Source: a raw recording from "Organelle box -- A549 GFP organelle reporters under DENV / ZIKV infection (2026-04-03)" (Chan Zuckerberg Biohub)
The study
Live A549 human lung adenocarcinoma cells, each well carrying one GFP-tagged organelle marker, were imaged in 3D every 6 hours on a spinning-disk confocal: dengue-infected, Zika-infected, or uninfected (two wells).

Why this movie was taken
It is one of 9 fields filmed with this marker in the dengue well (C2), part of a systematic collection across organelles and conditions; it was not chosen for what it shows. Left panel: GFP-tagged NCLN, an endoplasmic reticulum marker, as a maximum projection that may not span the cells' whole depth, reduced in size, shown at gamma 0.7; the brightest parts can saturate. Right panel: label-free phase, one plane, same field. Scale 0.352 µm per pixel. Only 4 frames, at 0, 6, 12 and 18 h after the first; filming began a few hours after virus was added, dose not given. No channel reports which cells are infected. Cells can move, divide or detach unseen between frames. Contrast is fixed; bleaching, drift and focus are uncorrected. Fields of one well may overlap and are not independent replicates.

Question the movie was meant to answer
Do the ER marker's distribution and brightness, and the cells' shape and number, change over 18 h in the dengue-infected well, and if so, how does this compare with the Zika and uninfected wells?

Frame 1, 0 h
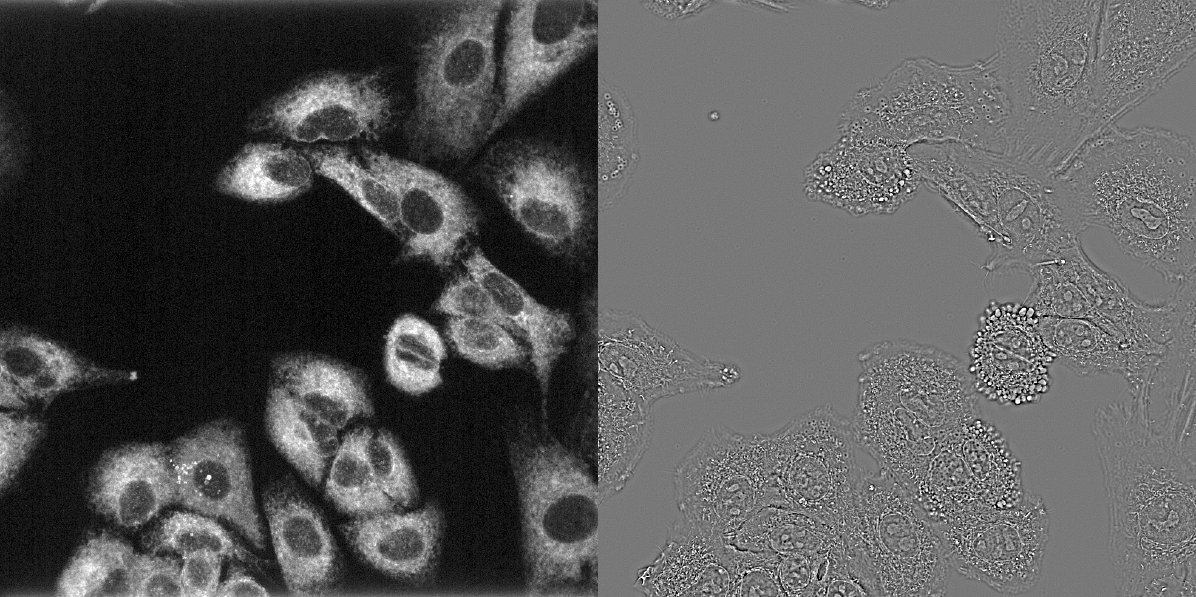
These A549 lung carcinoma cells carry GFP-tagged NCLN (nicalin), an ER membrane protein that, in other work, belongs to a ribosome-bound translocon helping multi-spanning proteins enter the membrane [PMC7505659]. The ER is continuous with the nuclear envelope and folds and inserts new proteins. Dengue depends on it: its polyprotein is made and inserted there, and its RNA is copied in remodelled ER membranes. The experiment asks whether this organelle is redistributed, or cells lost, as infection proceeds.

At this first time point, a few hours after virus was added, most cells look well spread and attached, in islands beside open substrate. NCLN fills the cytoplasm, usually densest around the nucleus and thinning toward the edge, and rims many of the dark nuclei, as expected of ER. The outermost upper-island cell already holds its densest ER on one side of its nucleus. A compact, blebbed pair faces each other across a straight NCLN-lined boundary; each half has a flattened nucleus with nucleoli visible in phase, so these are interphase cells pressed together, probably recent daughters, rather than chromosomes separating. Two other regions are blebbed without visible mitosis, perhaps after division or from stress. One cluster has lobed or fragmented nuclei, and one cell holds bright NCLN puncta over and beside its nucleus, possibly aggregates; similar puncta occur in an uninfected field of this series. None of these identifies infection, so this is an early reference rather than an uninfected baseline.

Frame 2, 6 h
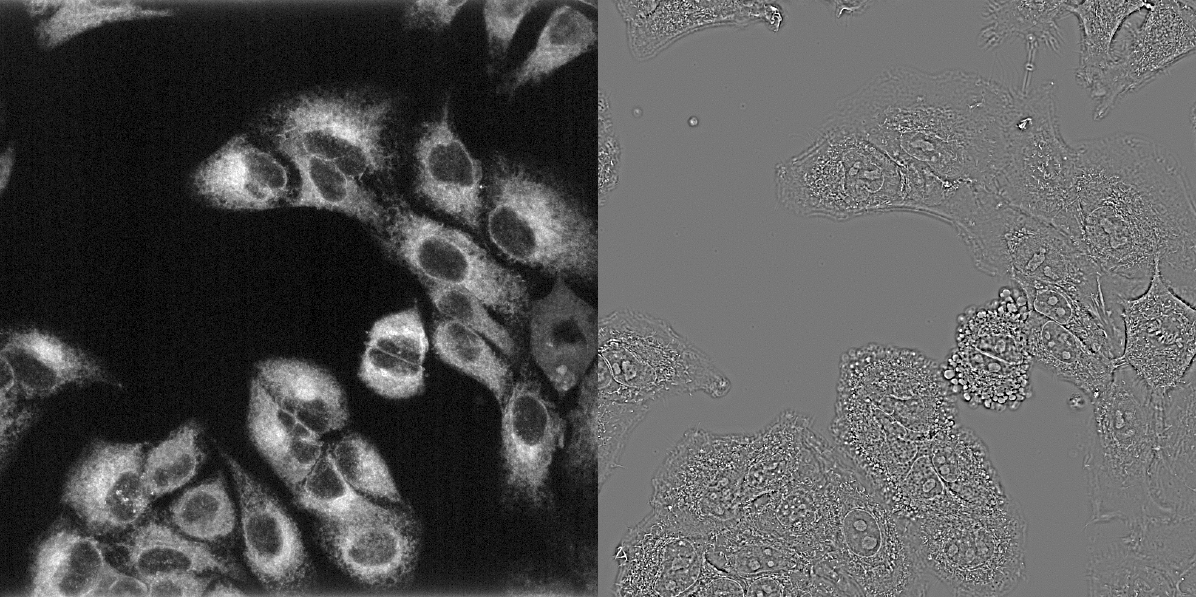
The cells keep moving and reshaping over these 6 hours, with no shared change in their ER: NCLN still rims most nuclei and thins toward the cell edge. A few cells, among them the outermost upper-island cell, do gather a denser NCLN patch on one side of the nucleus. That outermost cell, blebbed at 0 h, has flattened onto the substrate, so its blebbing was reversible rather than a sign of imminent death.

The compact pair is still blebbed, and its two nuclei are now thicker on either side of the NCLN-lined boundary. Nuclei that expand while the cells stay rounded would fit daughters that finished mitosis earlier and are slow to respread, though the division itself was not seen.

Near the cells that bridge the islands, an angular, partly retracted cell is probably in mitosis. Its weak NCLN is diffuse and leaves an irregular dark centre with no nuclear rim, and phase shows short, dense bars there instead of nucleoli, as condensed chromosomes would look once the envelope has broken down. A few bright round bodies lie at one end of it, of unknown nature. If this reading is right, at least one cell in the dengue well is still cycling. Nothing here yet shows a dengue-specific ER response.

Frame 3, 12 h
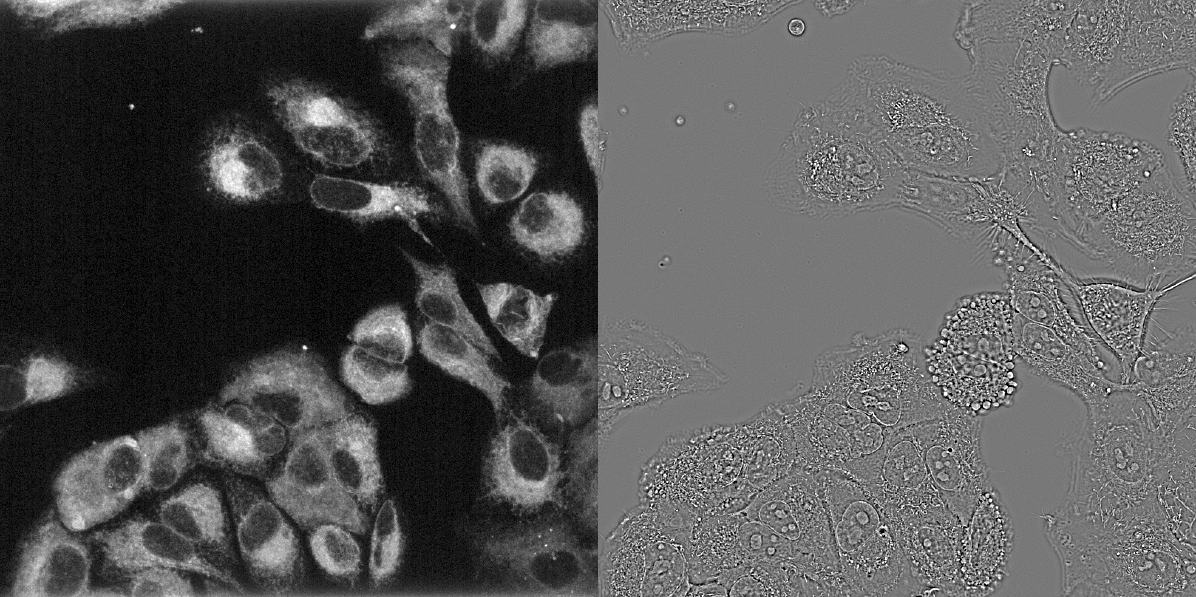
In several cells of both islands the ER has become more concentrated beside the nucleus, though not in all. In the upper island NCLN forms dense patches on one side of the nucleus, while phase shows thin lamella extending well beyond the bright ER. One of these cells has been lopsided since 0 h, but the contrast has sharpened: in two upper-island cells the patch peak was about 2.7 times the typical NCLN level around it at 0 h and is now 3.4 to 3.7 times. In the lower island a cell with a lobed nucleus does the same, its round nuclear lobes now lying along one face of a dense ER mass, and a few neighbours hold their ER to one side. The patches cover roughly 80 to 100 µm². In other work on live cells, Zika gathers ER into perinuclear replication compartments of 50 to 300 µm², increasingly from about 16 h after infection, and dengue also replicates in such compartments [PMC10754076]. That resemblance makes viral remodelling plausible, but cell polarity or thickness could produce a similar pattern in a projection, and no viral marker is present.

The cells bridging the islands have probably pulled on one another as they moved: they are narrower, with taut processes, and one angular cell has streaked, folded-looking NCLN around an irregular nucleus. I cannot trace it securely to an earlier cell.

The compact pair remains heavily blebbed, and deeper notches now mark the boundary between the two cells, so they have still not spread 12 h on. Weak adhesion or high cortical contractility is possible. Another blebbed cell sits at the lower island's edge, but widespread cell loss is not evident.

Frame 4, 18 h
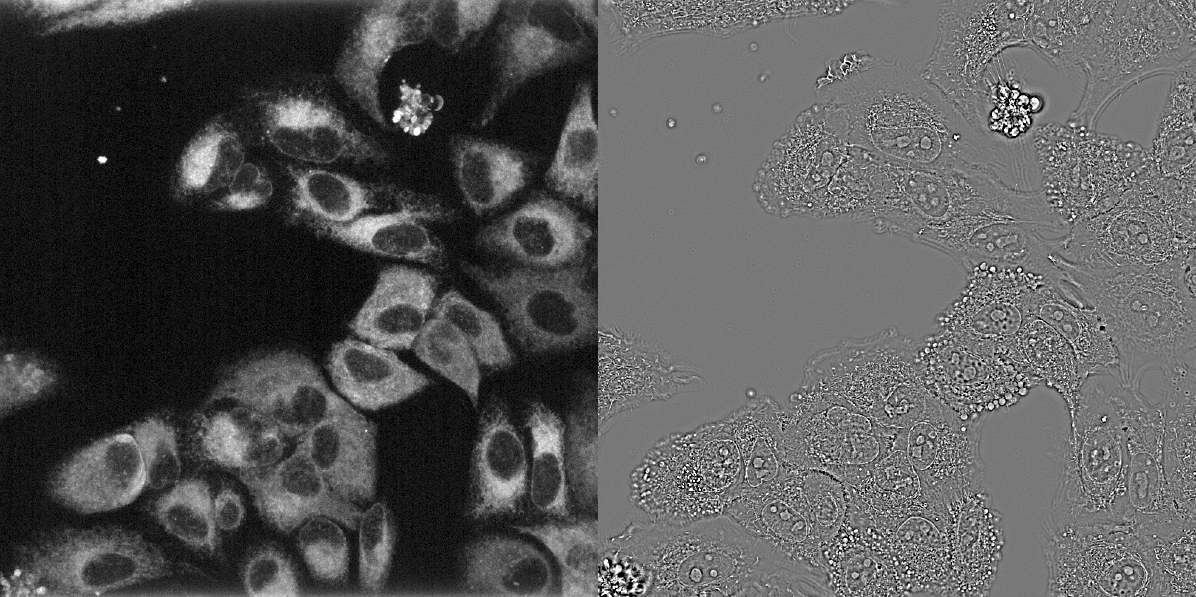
At least one cell has died, while most stay attached. Near the upper island a shrunken cluster of bright NCLN-containing fragments, refractile in phase, looks like an apoptotic cell broken into bodies; a similar refractile cluster has appeared at the field's edge beside the lower island. Dengue can kill cells, but sporadic death also occurs in uninfected cultures, and I cannot tell which cell died. The angular cell with streaked ER is no longer identifiable.

The compact pair has most likely flattened into two separate cells with oval nuclei, still fringed by blebs, so respreading was slow but possible.

One-sided NCLN patches persist in the upper island and in the lower-island cell with lobed nuclear profiles, so ER gathered this way stays put for hours. The outermost upper-island cell now adjoins lobed nuclear profiles, including a smaller unit with its own ER patch, perhaps from abnormal division. Elsewhere ER still surrounds nuclei. Typical NCLN brightness within cells is about 15% below its 0 h level, but it falls by 11 to 17% in uninfected fields too, so bleaching or general cell spreading explains it as well as infection does. The lasting one-sided patches are therefore the better candidate for a viral effect, though without a marker of infected cells they remain unproven.

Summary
NCLN sits in the ER membrane, which surrounds the nucleus and extends toward the cell edge. In other work, dengue makes its proteins and copies its RNA on this membrane, and Zika and dengue replicate in ER gathered beside the nucleus [PMC10754076]. At 0 h most cells were spread, with NCLN densest around the nucleus and one upper-island cell already lopsided. By 6 h they had moved and reshaped, without a shared ER change, and one angular cell was probably in mitosis. By 12 h some cells in both islands held sharper, denser NCLN patches on one side of the nucleus, in places against lobed nuclei, while thin lamellae reached well beyond; cells bridging the islands were narrow and taut. By 18 h the patches remained in some cells, and at least one cell had probably died by apoptosis, leaving NCLN-containing fragments. A compact, blebbed pair, already two interphase cells at 0 h, stayed compact through 12 h and had most likely respread by 18 h. Overall a minority of cells reorganised their ER, and most remained attached.

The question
The movie answers part of it. NCLN distribution changed in some cells: in three followed cells the one-sided patch rose from 2.3 to 2.7 times its surroundings at 0 h to 3.4 to 3.7 times at 12 h. Comparison with five other fields suggests this is commoner in the infected wells. One conservative threshold, which missed some visible patches, found compact patches eight times over the four frames here, ten times in a second dengue field (two of them already at 0 h), twice in a Zika field, and once in three uninfected fields together. Brightness does not separate the wells: typical in-cell NCLN fell about 15% here and 11 to 17% in the uninfected fields. Cell-covered area stayed near one third here (33% to 34%), while it rose by about a third or more in the three uninfected fields and the Zika field, and less in the other dengue field, which may mean slower growth or simply migration across the field edge. Fragmented dead cells are visible at 18 h in the two dengue fields and the Zika field, and none was seen in the uninfected ones. These are few fields, those of one well are not independent, and no infected cell is identified, so the differences fit infection without proving it.

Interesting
1. One lower-island cell has a bright NCLN crescent against its nucleus at 12 h, and a similar crescent at 18 h; another dengue field shows one at 12 h. It could be stacked ER, an effect of marker expression, viral remodelling, or membrane seen edge-on. I am fairly sure of the pattern, unsure of its cause. Full z-stacks, dsRNA staining and correlative electron microscopy could separate these.

2. Several nuclei in the lower island lie in nearly continuous NCLN signal at 18 h, some lobed, with few clear boundaries. This could be a multinucleate cell from failed cytokinesis or fusion, or simply overlapping cells; my confidence is low. A large binucleate cell in an uninfected field shows that multinucleate cells need no virus. Membrane and DNA dyes, with imaging every few minutes, would tell. Lobed nuclei at 0 h suggest some abnormality predates these frames.

3. The compact pair blebbed for at least 12 h and still has marginal blebs after respreading. Blebbing was clearly compatible with survival, and a compact blebbed cell also occurs in an uninfected field, so it is not a sign of infection. Weak adhesion or high cortical contractility might sustain it; myosin inhibition and adhesion markers would test this.

